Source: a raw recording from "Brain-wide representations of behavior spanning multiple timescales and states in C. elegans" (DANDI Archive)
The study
The authors record neurons across the head of freely crawling adult C. elegans while measuring locomotion and feeding with a separate camera. They ask how neurons represent behaviour, over which timescales, and how this depends on the animal's state.

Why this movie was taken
It is one of 38 worms in the collection, not chosen for what it shows; some animals received one brief heat pulse. This is a young adult of NeuroPAL strain SWF702. A stage tracks the head under a spinning-disk confocal. Spots are neuronal nuclei, not identified here. Left: GCaMP (brighter with calcium) as recorded, turning with the head. Top right: the same, centred and rotated to hold the head roughly still. Bottom right: calcium-insensitive red nuclear markers, aligned alike; changes shared by the right panels are motion or focus. An infrared laser warms the worm by about 10 C for 1 s at about 16 s, gone within 3 s. The clip is 100 volumes (775-874 of 1615), about 0.6 s apart, 0 to 59.55 s. Pixels are 0.36 µm. Frames are lightly smoothed maximum projections, so depth is lost; fast movement smears nuclei. Contrast is fixed; bleaching is uncorrected; the picture may be rotated or mirrored.

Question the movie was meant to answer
How, if at all, do head-neuron calcium signals and head movement change over the minute around the heat pulse?

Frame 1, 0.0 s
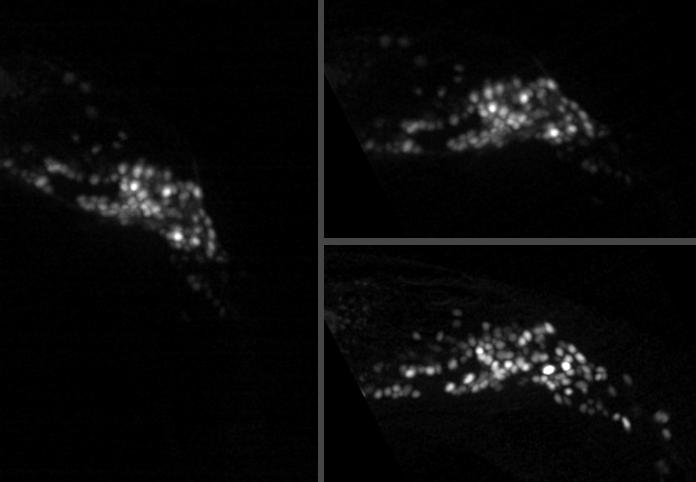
The worm's brain is on view: roughly a hundred or more neuronal nuclei packed into ganglia around the pharynx and nerve ring, the neuropil where their processes synapse. The densest cluster is probably the main head ganglia. Sparser nuclei run forward toward the nose (lower right), and two files trail back toward the body, at least one probably ventral (retrovesicular ganglion or start of the nerve cord).

Sensory neurons feed interneurons, which set forward or backward crawling, while head motor neurons bend the neck by contracting muscle on one side and relaxing it on the other. Other work shows that noxious heat excites thermosensory neurons, including AFD and FLP, and drives reversal through command interneurons such as AVA. The pulse at about 16 s tests whether that cascade, and any longer-lasting state, appears here.

Now, before heat, the animal holds its head flexed, the chain of ganglia curving away from the body axis toward the nose. GCaMP is very uneven: a few nuclei stand out over many moderate ones, and the brightest do not simply match the brightest red nuclei. Such differences may reflect calcium, but also unequal expression or depth, so one frame cannot say which neurons are active; only change over time can.

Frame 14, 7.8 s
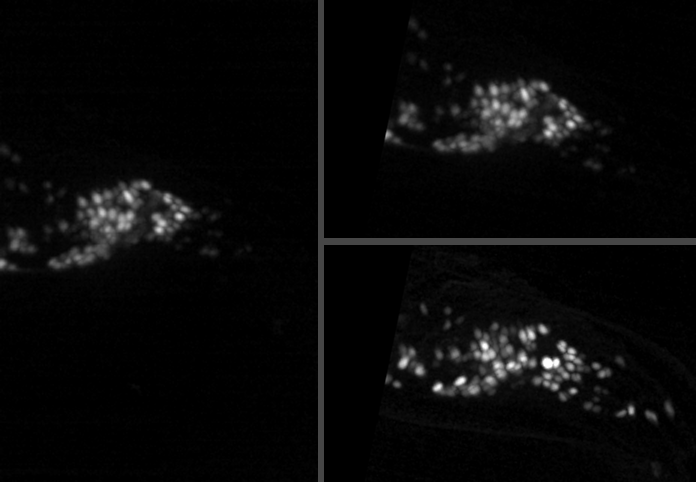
Before any heat, the worm bends its head and then starts to back up, and calcium falls in neurons that were active until then. The flexed head straightens within about 1 s, stays only gently bent until about 4 s, flexes strongly toward its original side by 6.6 to 7.2 s and has partly released by 7.8 s. Alternating contraction of neck muscle on opposite sides, set by head motor neurons, would produce this. The tracked view cannot show direction, but the behaviour camera scores backward crawling from 6.6 s.

One nucleus toward the rear of the main cluster outshines its neighbours until 6.6 s, joined by an adjacent one from about 5.4 s. By 7.8 s each has lost roughly a third of its brightness while red nuclei there stay bright and distinct, so this is probably a real calcium fall. Its timing fits neurons active in forward crawling, such as AVB in other work [PMC8439659], but identity is unknown. A few nuclei in the forward group dim and brighten as the head moves, hinting at head-bend coding, although one cycle, and tissue tilting in depth, leave that unproven.

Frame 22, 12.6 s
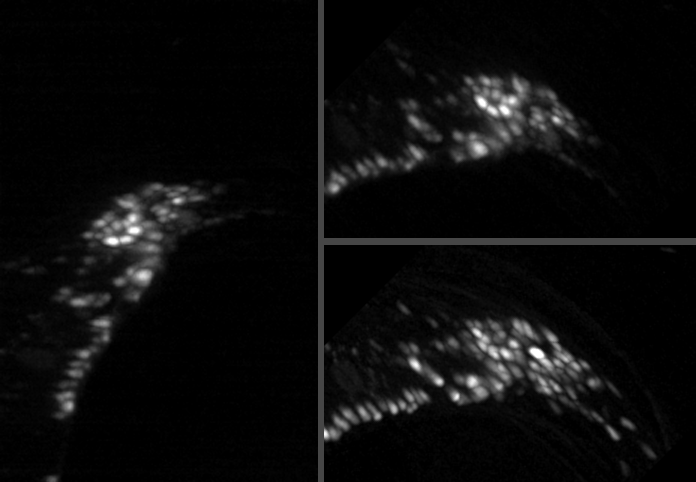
Still before the heat, the worm is backing up, as scored by the behaviour camera, and curls its neck into a deep bend while another set of neurons becomes active. At 8.4 s every nucleus smears lengthwise in both channels, from worm or stage motion, so calcium cannot be read there. The head is only gently flexed until about 10.8 s, then the neck curves strongly by 12.0 to 12.6 s. This brings a single file of nuclei into view on the concave side, probably ventral cord motor neurons. If so, ventral neck muscles are contracting, and the earlier guess that this file is ventral gains support.

Three or four nuclei along the rear and cord-facing side of the main cluster brighten from about 10 s and stand out by 12.6 s, roughly doubling without matching red gains, joined by one nearer the cord. The two rear neurons that dominated before 6.6 s stay dim. Calcium that builds up a few seconds into backing, before the deep bend, fits backward-command neurons such as AVA, AIB or RIM in other work [PMC8439659] at least as well as ventral-bending SMDV or RIV; identity is unknown. This spontaneous reversal is the baseline for judging the heat.

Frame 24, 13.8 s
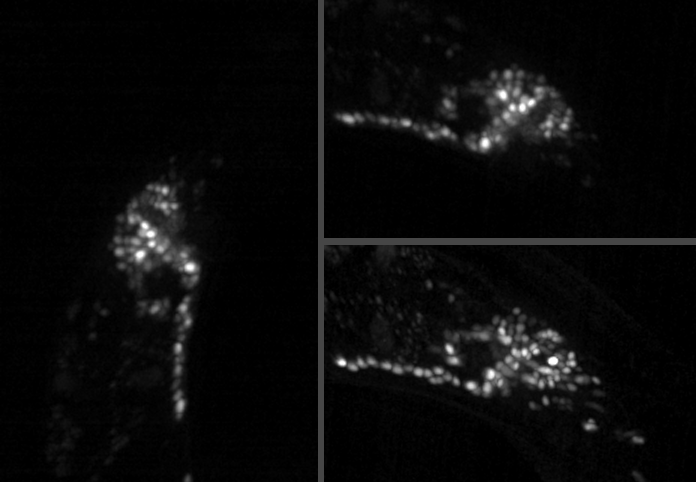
Still before the heat, the worm partly releases its deep neck bend, and much of the calcium signal outlasts it. Within 1.2 s, the file of cord nuclei and the ganglia ahead of it swing closer to one line, although the nose still tips toward the cord side. This fits neck muscles relaxing on the concave, probably ventral, side while those opposite shorten. Nuclei drawn out in one direction at 12.6 s are round by 13.8 s in both channels, so the head has probably slowed. A nucleus-free space now opens between the main cluster and the cord-side ganglion, perhaps where pharynx lies.

The bright nucleus near the cord stays prominent, as do several in the main cluster, although rearrangement makes one-to-one matching uncertain. No clear calcium fall accompanies the release. That weakens tight coupling to the momentary bend and leaves slower decay or a motor-state signal possible; slow GCaMP clearance could also contribute.

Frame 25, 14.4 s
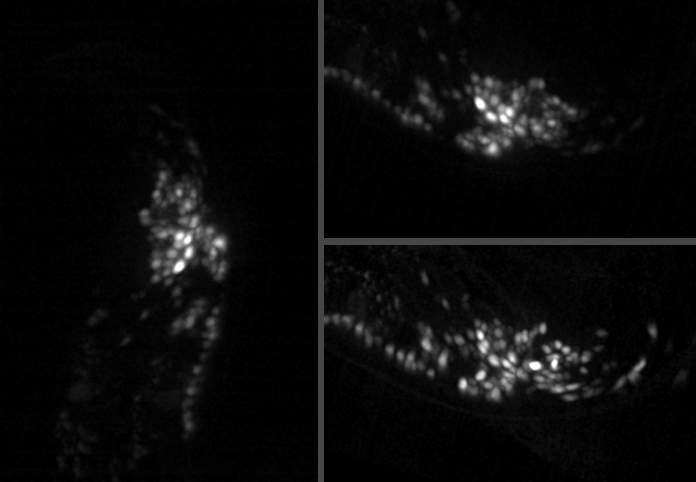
Still before the heat, the worm carries its neck through straight and into a bend away from the cord, all within 0.6 s, just as the behaviour camera scores the end of its spontaneous reversal. The cord nuclei and the ganglion ahead of them now lie on the convex side, and the nose curves the other way. If the cord side is ventral, dorsal neck muscles are now shortening as ventral ones relax, completing the release that began at 13.8 s. The part nearest the cord led and the nose followed, the order expected of a bend travelling forward along a backing worm. Red nuclei near the nose are drawn out, so the tip is probably still moving.

Calcium mostly outlasts the change of bend. Three or four nuclei along the rear and cord-facing side of the main cluster stay bright, which favours a motor-state signal over coding of the momentary bend. The bright nucleus near the cord is less intense than at 13.8 s but still leads its ganglion, and nuclei there are drawn out and rearranged, so one weaker volume does not establish a calcium fall. The cord nuclei dim in both channels, so focus or motion could explain much of their loss.

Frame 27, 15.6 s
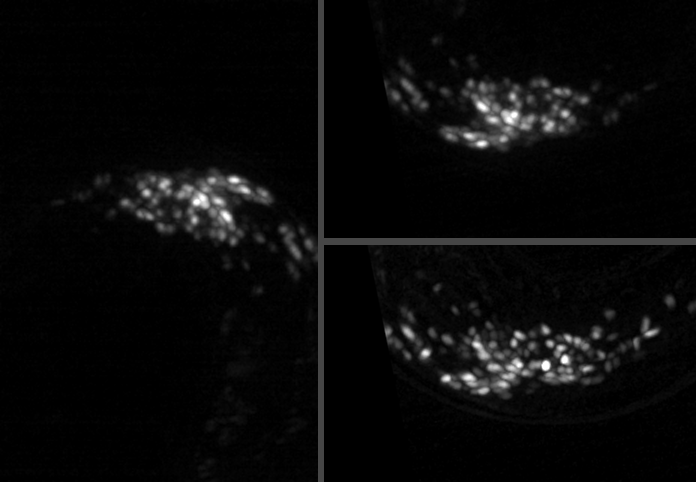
Just before the heat pulse, the worm drives its neck much further into the bend away from the cord, about a second after its spontaneous reversal ended, so the heat will find it already in a strong swing, perhaps the turn that closes that reversal. The head turns steadily from roughly in line with the body to nearly a right angle by 15.6 s, with the cord-side ganglia along the outer curve. If the cord is ventral, dorsal neck muscles are shortening strongly. Nuclei on the outer curve look drawn out lengthwise in both channels, either from tissue stretch or because that part is still moving; most of the forward group stays rounder.

The brightest rear nucleus of the main cluster holds through 15.0 s but no longer dominates at 15.6 s, when its red signal also weakens, so a calcium fall is suggestive but unproven. In the cord-side ganglion, one nucleus stands out at 15.0 s without matching red. It is probably the near-cord cell that was prominent at 13.8 s, now bright in the opposite bend, which argues against simple coupling to cord-side bending.

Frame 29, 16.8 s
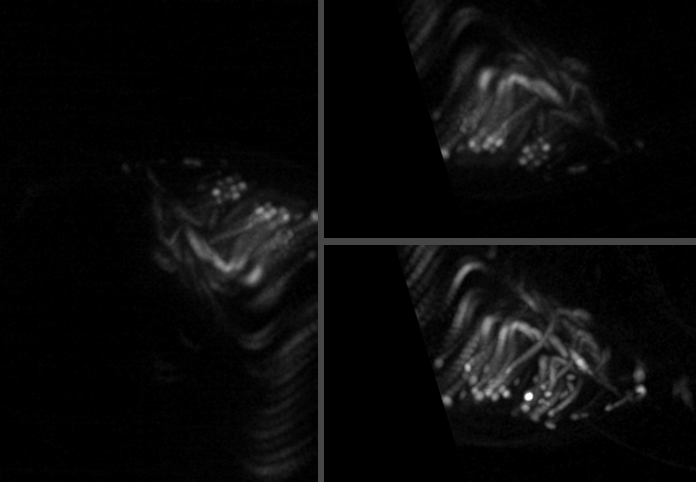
The worm makes a fast, large movement about when the heat arrives, as expected if thermosensory neurons have triggered an escape, though direction cannot be read. At 16.2 s, probably just after the laser came on, nuclei are still round and the neck still bends strongly away from the cord. Several main-cluster nuclei remain bright, with no ganglion-wide calcium surge.

By 16.8 s most nuclei are drawn into long, bent paths in both channels, while a few clusters stay round. Optical slices are taken in sequence, so the head probably moved for only part of the volume and changed course. Stage correction may add to these tracks. Reversal driven by AVA and its partners is the likely response from other work, but the similar jerk at 8.4 s came without heat, so timing alone cannot prove cause. Smearing spreads each nucleus's light, so the overall dimming is not evidence of falling calcium, and any immediate heat response is hidden here.

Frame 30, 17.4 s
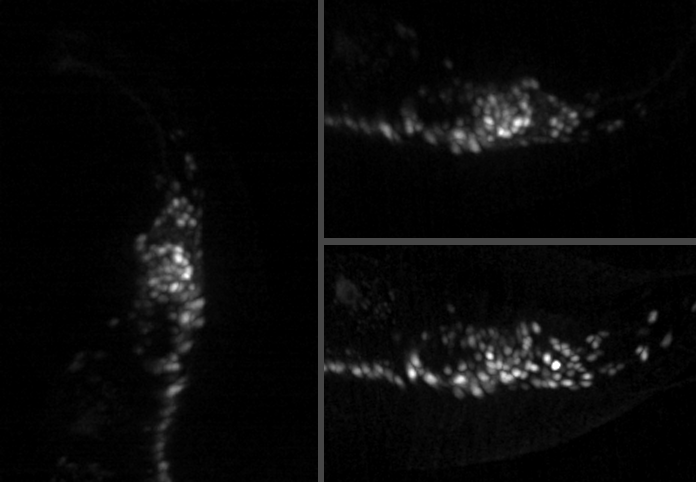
Within 0.6 s of the violent movement, about a second and a half after the heat began, the worm has pulled its neck nearly straight and is starting to back up: the behaviour camera scores a reversal from 17.5 s. The main ganglia and the cord nuclei behind them now form one line, and only the region near the nose still curves away from the cord side. If the cord is ventral, dorsal neck muscles have relaxed behind a nose that still holds part of the old bend. In other work, forward-moving worms almost always reverse when heated like this [PMC7100941], so a heat-driven escape is likely, although this worm had also reversed on its own some ten seconds earlier.

Most nuclei are resolved again, so calcium is readable. Several main-cluster neurons, mostly toward the cord side, outshine their neighbours more than their red signal predicts, suggesting raised calcium; the smear and rearrangement hide whether the heat raised it. The bright cord nuclei are also bright in red, so improved focus may explain them. Heat has produced no obvious brain-wide surge; any response is probably confined to a subset.

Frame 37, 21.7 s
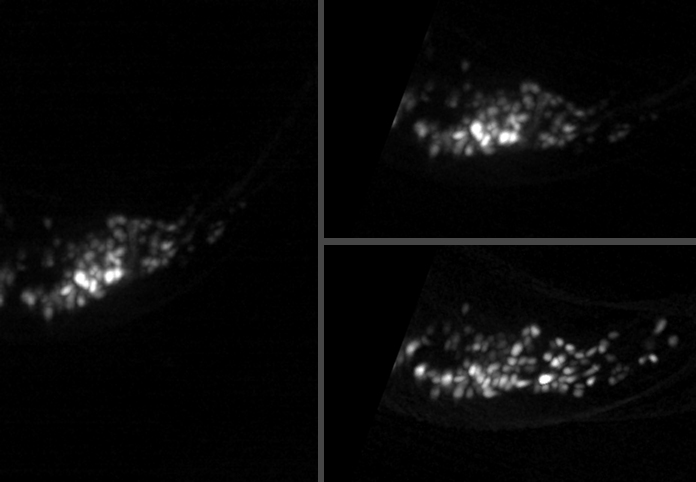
The worm backs away after the heat, bending its neck both ways, and a group of main-cluster neurons becomes strongly active. The behaviour camera scores backward crawling throughout. The nose tips toward the cord side by 18.6 to 19.2 s, then the neck bends the other way, with the cord nuclei on the outer curve from 19.8 to 20.5 s. Between 21.1 and 21.7 s the head swings much of a quarter turn. If the cord is ventral, dorsal neck muscles are probably shortening. Because the worm is still reversing, these are bends of backward crawling rather than the turn that ends an escape.

Three main-cluster neurons on the rear and cord-facing side already stand out at 18.0 s, about half a second after backing began, and the group grows brighter through 21.7 s without matching red gains, so its calcium has probably risen. These appear to be the same neurons that brightened in the spontaneous reversal at 10 to 15 s. The warming should have gone by about 19 s while their signal still climbs, so this fits a backward motor command or lasting state better than direct heat sensing; AVA, AIB and RIM are candidates only. Most other neurons show no comparable rise.

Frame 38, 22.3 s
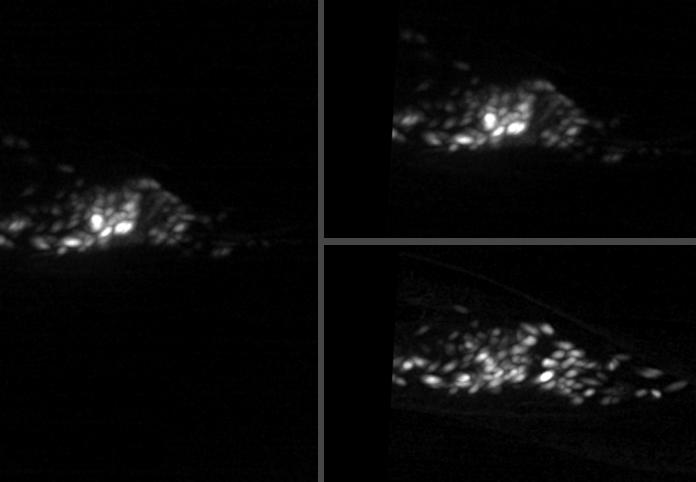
The worm quickly releases the sharp bend, and the small group of bright neurons keeps its calcium as the posture changes. Within 0.6 s the neck comes nearly straight and the nose dips slightly toward the cord side. If the cord is ventral, dorsal neck muscles are relaxing as ventral ones begin to shorten. Many nuclei look drawn out along the head's axis in both channels, so the head is probably still moving.

The two or three dominant cord-side neurons of the main cluster still outshine their neighbours without comparable red dominance. That weakens a strict link to the momentary bend and favours a slower motor command or lasting state, although GCaMP may simply not have had time to decay. Another nucleus behind them, along the cord-side edge, stands out more than before, but it is also bright and elongated in red, so rising calcium is unproven. The forward ganglion stays moderate, so the activity still looks confined to a subset about 6 s after the heat.

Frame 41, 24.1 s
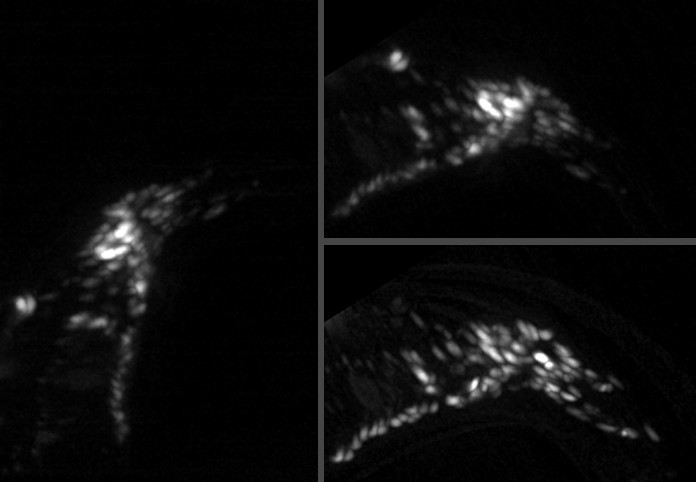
The worm, still backing, throws its head into a deep bend toward the cord side, and a pair of cells far behind lights up abruptly. The neck curves gently by 22.9 s, then sharply by 23.5 s, and by 24.1 s the head is at nearly a right angle to the cord, which now follows the inner curve. If the cord is ventral, ventral neck muscles are shortening strongly. A ventral turn usually closes an escape reversal as forward crawling restarts [PMC3614513], but the behaviour camera still scores backing here, and a similar curl at 12.6 s came without heat, so this is more likely a deep bend within the reversal.

The dominant main-cluster neurons stay bright through opposite bends, while the red-bright forward ganglion stays moderate. That further weakens dorsal-bending SMDD and favours a backward command such as AVA, AIB or RIM. The rear pair, opposite the cord, was visible but dim before the heat, at 18.0 s and still at 22.3 s; after a second out of view it is roughly nine times brighter at 24.1 s. With its neighbours little changed, that is probably a large, fast calcium rise, beginning six to eight seconds after heat onset. The delay argues against direct heat sensing; the deep bend or the reversal could drive it instead.

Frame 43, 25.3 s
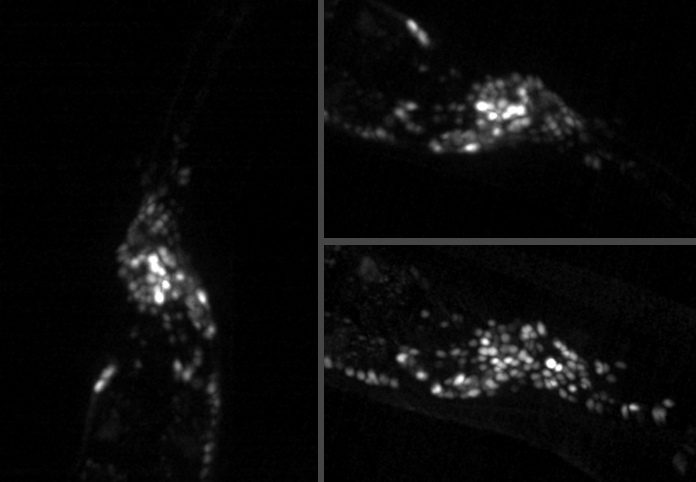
The worm releases its deep cord-side bend while backing, and an opposite curve appears behind it. By 24.7 s nuclei are round again in both channels, so the head has slowed, and the neck curves only gently. By 25.3 s the cord-side ganglion lies on the outer curve while the nose still tips toward the cord, giving a shallow S. If the cord is ventral, dorsal muscles now shorten behind the nerve ring as ventral ones relax. The new bend appears toward the body first, as expected of a wave travelling forward along a worm that the behaviour camera scores as reversing.

Several central main-cluster neurons still outshine their neighbours, without matching red dominance. This brightness has lasted about seven seconds across opposite bends, which favours sustained activity over slow GCaMP decay, although crowding makes cell matching uncertain. One cord-side ganglion nucleus also stays prominent through the release, but it lies among red-bright nuclei. The rear pair opposite the cord is brightest at 24.7 s, with a process trailing back from it, and only slightly dimmer at 25.3 s as the bend changes sides. Since the same pair was dim until 22.3 s, high GCaMP expression cannot explain this; its calcium has probably risen.

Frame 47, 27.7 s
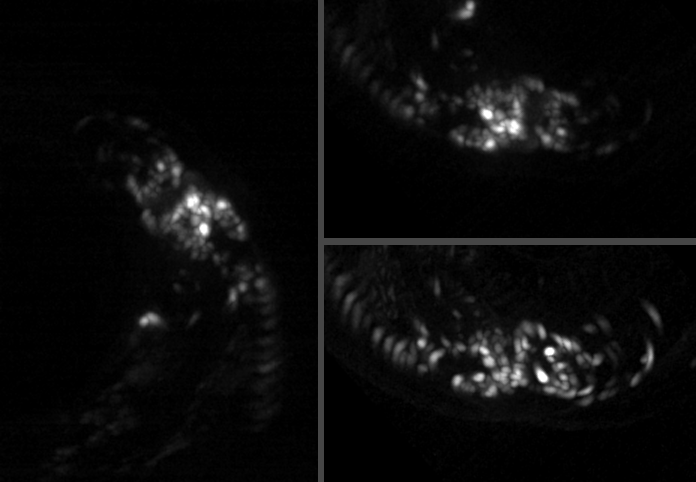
The worm ends its reversal in a deep bend away from the cord, extending the shallow S of 25.3 s to the nose. The nose still tips slightly toward the cord at 25.3 s, lines up by 26.5 s and curls fully the other way by 27.7 s, while the cord region behind is already curved. If the cord is ventral, dorsal muscles shorten first behind the nerve ring, then nearer the nose. This back-to-front order fits the backing that the behaviour camera scores until 27.1 s. The bend is therefore at its deepest just as direction switches, but away from the cord, whereas escape turns in other work are usually ventral [PMC3614513]. By 27.7 s cord and nose nuclei are smeared in both channels while the main ganglia are sharper, so the ends are swinging fast around them. A gap opens ahead of the main cluster, perhaps the nerve ring.

Several central main-cluster neurons stay bright through this third bend and to the end of backing, again favouring a reversal command or state, though such activity also arose in the spontaneous reversal. One cord-side ganglion neuron weakens around 26.5 to 27.1 s, but a bright nucleus there by 27.7 s leaves no clear calcium fall. The rear pair opposite the cord fades to about half its peak, so its calcium is probably falling.

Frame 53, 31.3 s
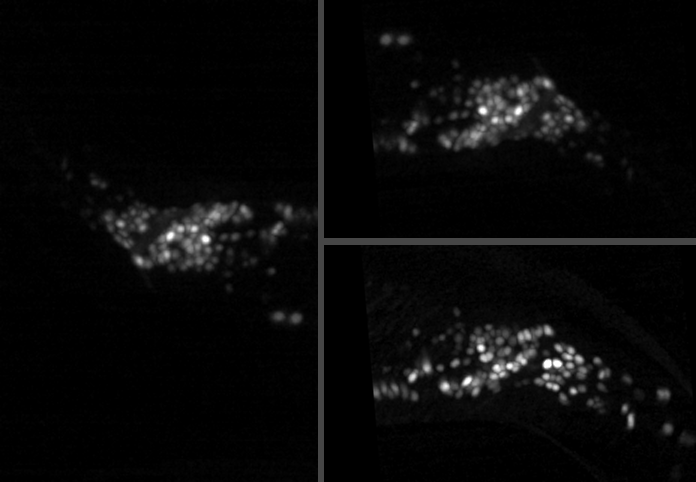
The worm now crawls forward, as scored by the behaviour camera, and lets go of its deep bend into a calmer, slower swing. Its nose uncurls first quickly, by 28.9 s, and the neck is nearly straight by 29.5 s; the nose then tips gradually toward the cord side through 31.3 s while the neck behind bends less. If the cord is ventral, ventral muscles are now shortening near the nose. This nose-first order is the one expected of forward crawling, and it contrasts with the back-to-front bend of the reversal.

The neurons active in the reversal part ways as it ends. Two along the cord-facing side of the main cluster lose roughly a third or more of their signal by about 30 s. Two others can be followed from 28.3 s onward and stay bright as the bend reverses, about 15 s after the heat, so their calcium outlasts the backing itself; the rearmost coincides with a red-bright nucleus, so expression may contribute. In the cord-side ganglion, a neuron prominent at 28.3 to 29.5 s fades into its neighbours by 31.3 s while red nuclei there remain bright, so its calcium probably falls after the bend releases. The rear pair opposite the cord is down to about a third of its peak. No ganglion-wide change appears.

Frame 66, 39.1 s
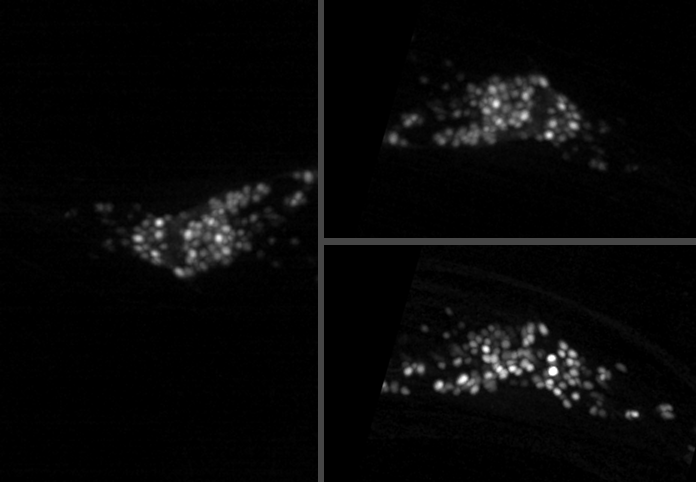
The worm crawls forward with slower head swings and a straighter neck, its reversal-linked calcium fades, and other neurons come up instead. The nose keeps its tip toward the cord side through 33.7 s while the whole head slews that way. By 36.7 s the head has swung back away from the cord, nearly straight, and by 39.1 s the nose again dips toward the cord. The behaviour camera scores forward crawling throughout.

The two dominant main-cluster neurons stay bright through 33.7 s, weaken from 34.9 s and no longer stand apart together by 36.7 s. Red nuclei there remain bright, so calcium has probably fallen, about 20 s after the heat and some 9 s after backing stopped; their state outlasts the movement. The central neuron that stands out at 37.9 s lies beside them and appears to be a different cell, the one that was bright before 6.6 s and dim through both reversals, so it probably reflects a forward state returning. Meanwhile, forward-ganglion neurons brighten gradually from about 29 s, and three or four stand out by 39.1 s without matching red gains. Their calcium is probably rising, perhaps in forward-active or head-bending cells such as RME, though that ganglion also separates from its neighbours as the tissue rearranges.

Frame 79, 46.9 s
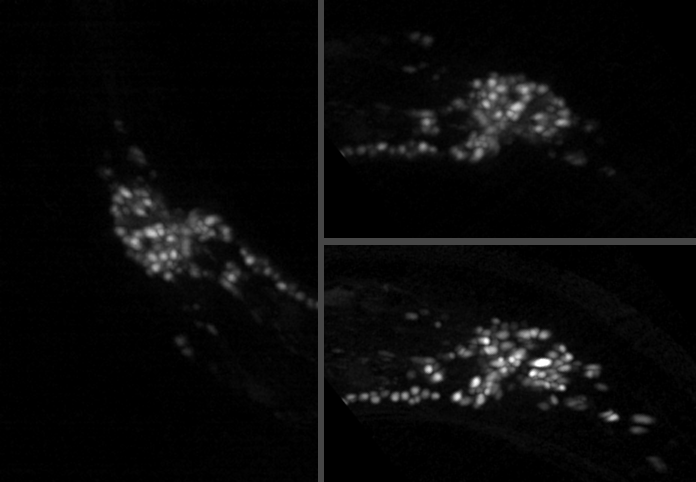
The worm crawls forward with alternating neck bends, then backs up again from 44.5 s by the behaviour camera, and its forward-linked calcium drops. The nose-dipped head of 39.1 s is nearly straight by 41.5 s. By 43.3 s the neck curves away from the cord, which lies on the outer curve through 45.7 s. By 46.9 s the cord is straight and the nose tips back toward it. If the cord is ventral, dorsal then ventral muscles shorten.

The neuron toward the rear of the main cluster that returned at 37.9 s stays bright through 44.5 s, despite the change of bend, then falls to about half within a second or so of backing while red nuclei remain bright. This is the second reversal, after that at 6.6 s, to coincide with its decline, so it is probably a forward-active cell. The neurons that dominated the two longer reversals recover only modestly in this brief one, so their strong activity may need longer backing or a stronger drive. The forward-ganglion neurons are prominent at 41.5 s, weaker at 43.3 s and partly restored at 44.5 s, which does not match bend direction simply. Stretched nuclei at 46.9 s, in both channels, make finer comparison unsafe.

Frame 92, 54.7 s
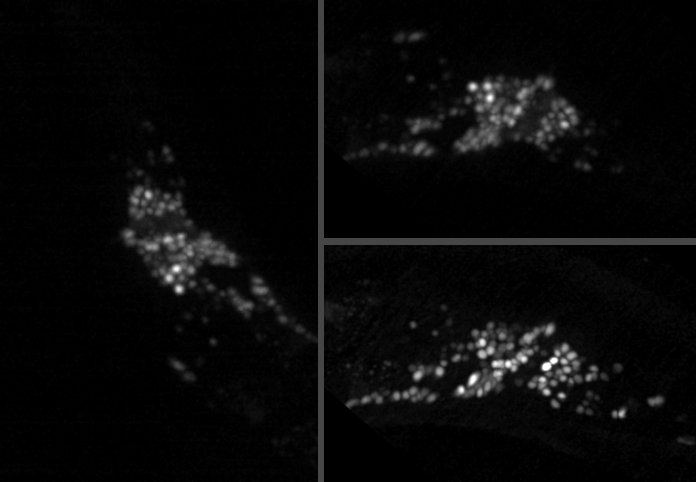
The worm ends its brief reversal at about 47.5 s with a deep curl toward the cord, resumes forward crawling by the behaviour camera, and a small group of rear main-cluster neurons becomes active. The neck curls deeply by 48.1 s, with cord nuclei smeared sideways in both channels as that region sweeps fast. It is almost straight by 49.3 s and curves away from the cord by 50.5 s. The bend then eases, and the nose tips back cordward by 54.7 s. If the cord is ventral, the curl is a ventral turn at the switch to forward, as in other work [PMC3614513], unlike the dorsal bend that closed the reversal after the heat.

One rear neuron stands out by 52.3 s and holds through 53.5 s; it is the cell that was bright in earlier forward crawling. By 54.7 s two or three along the rear rim opposite the cord dominate with it. Red nuclei there show no matching gain, so calcium has probably risen. One of these, at the very edge, stayed dim through both longer reversals and the long forward run and has now gained about three and a half fold. The neurons that brightened before and after the heat are different cells nearer the cord, and they stay moderate here. Over 35 s after the heat, this rise is probably spontaneous.

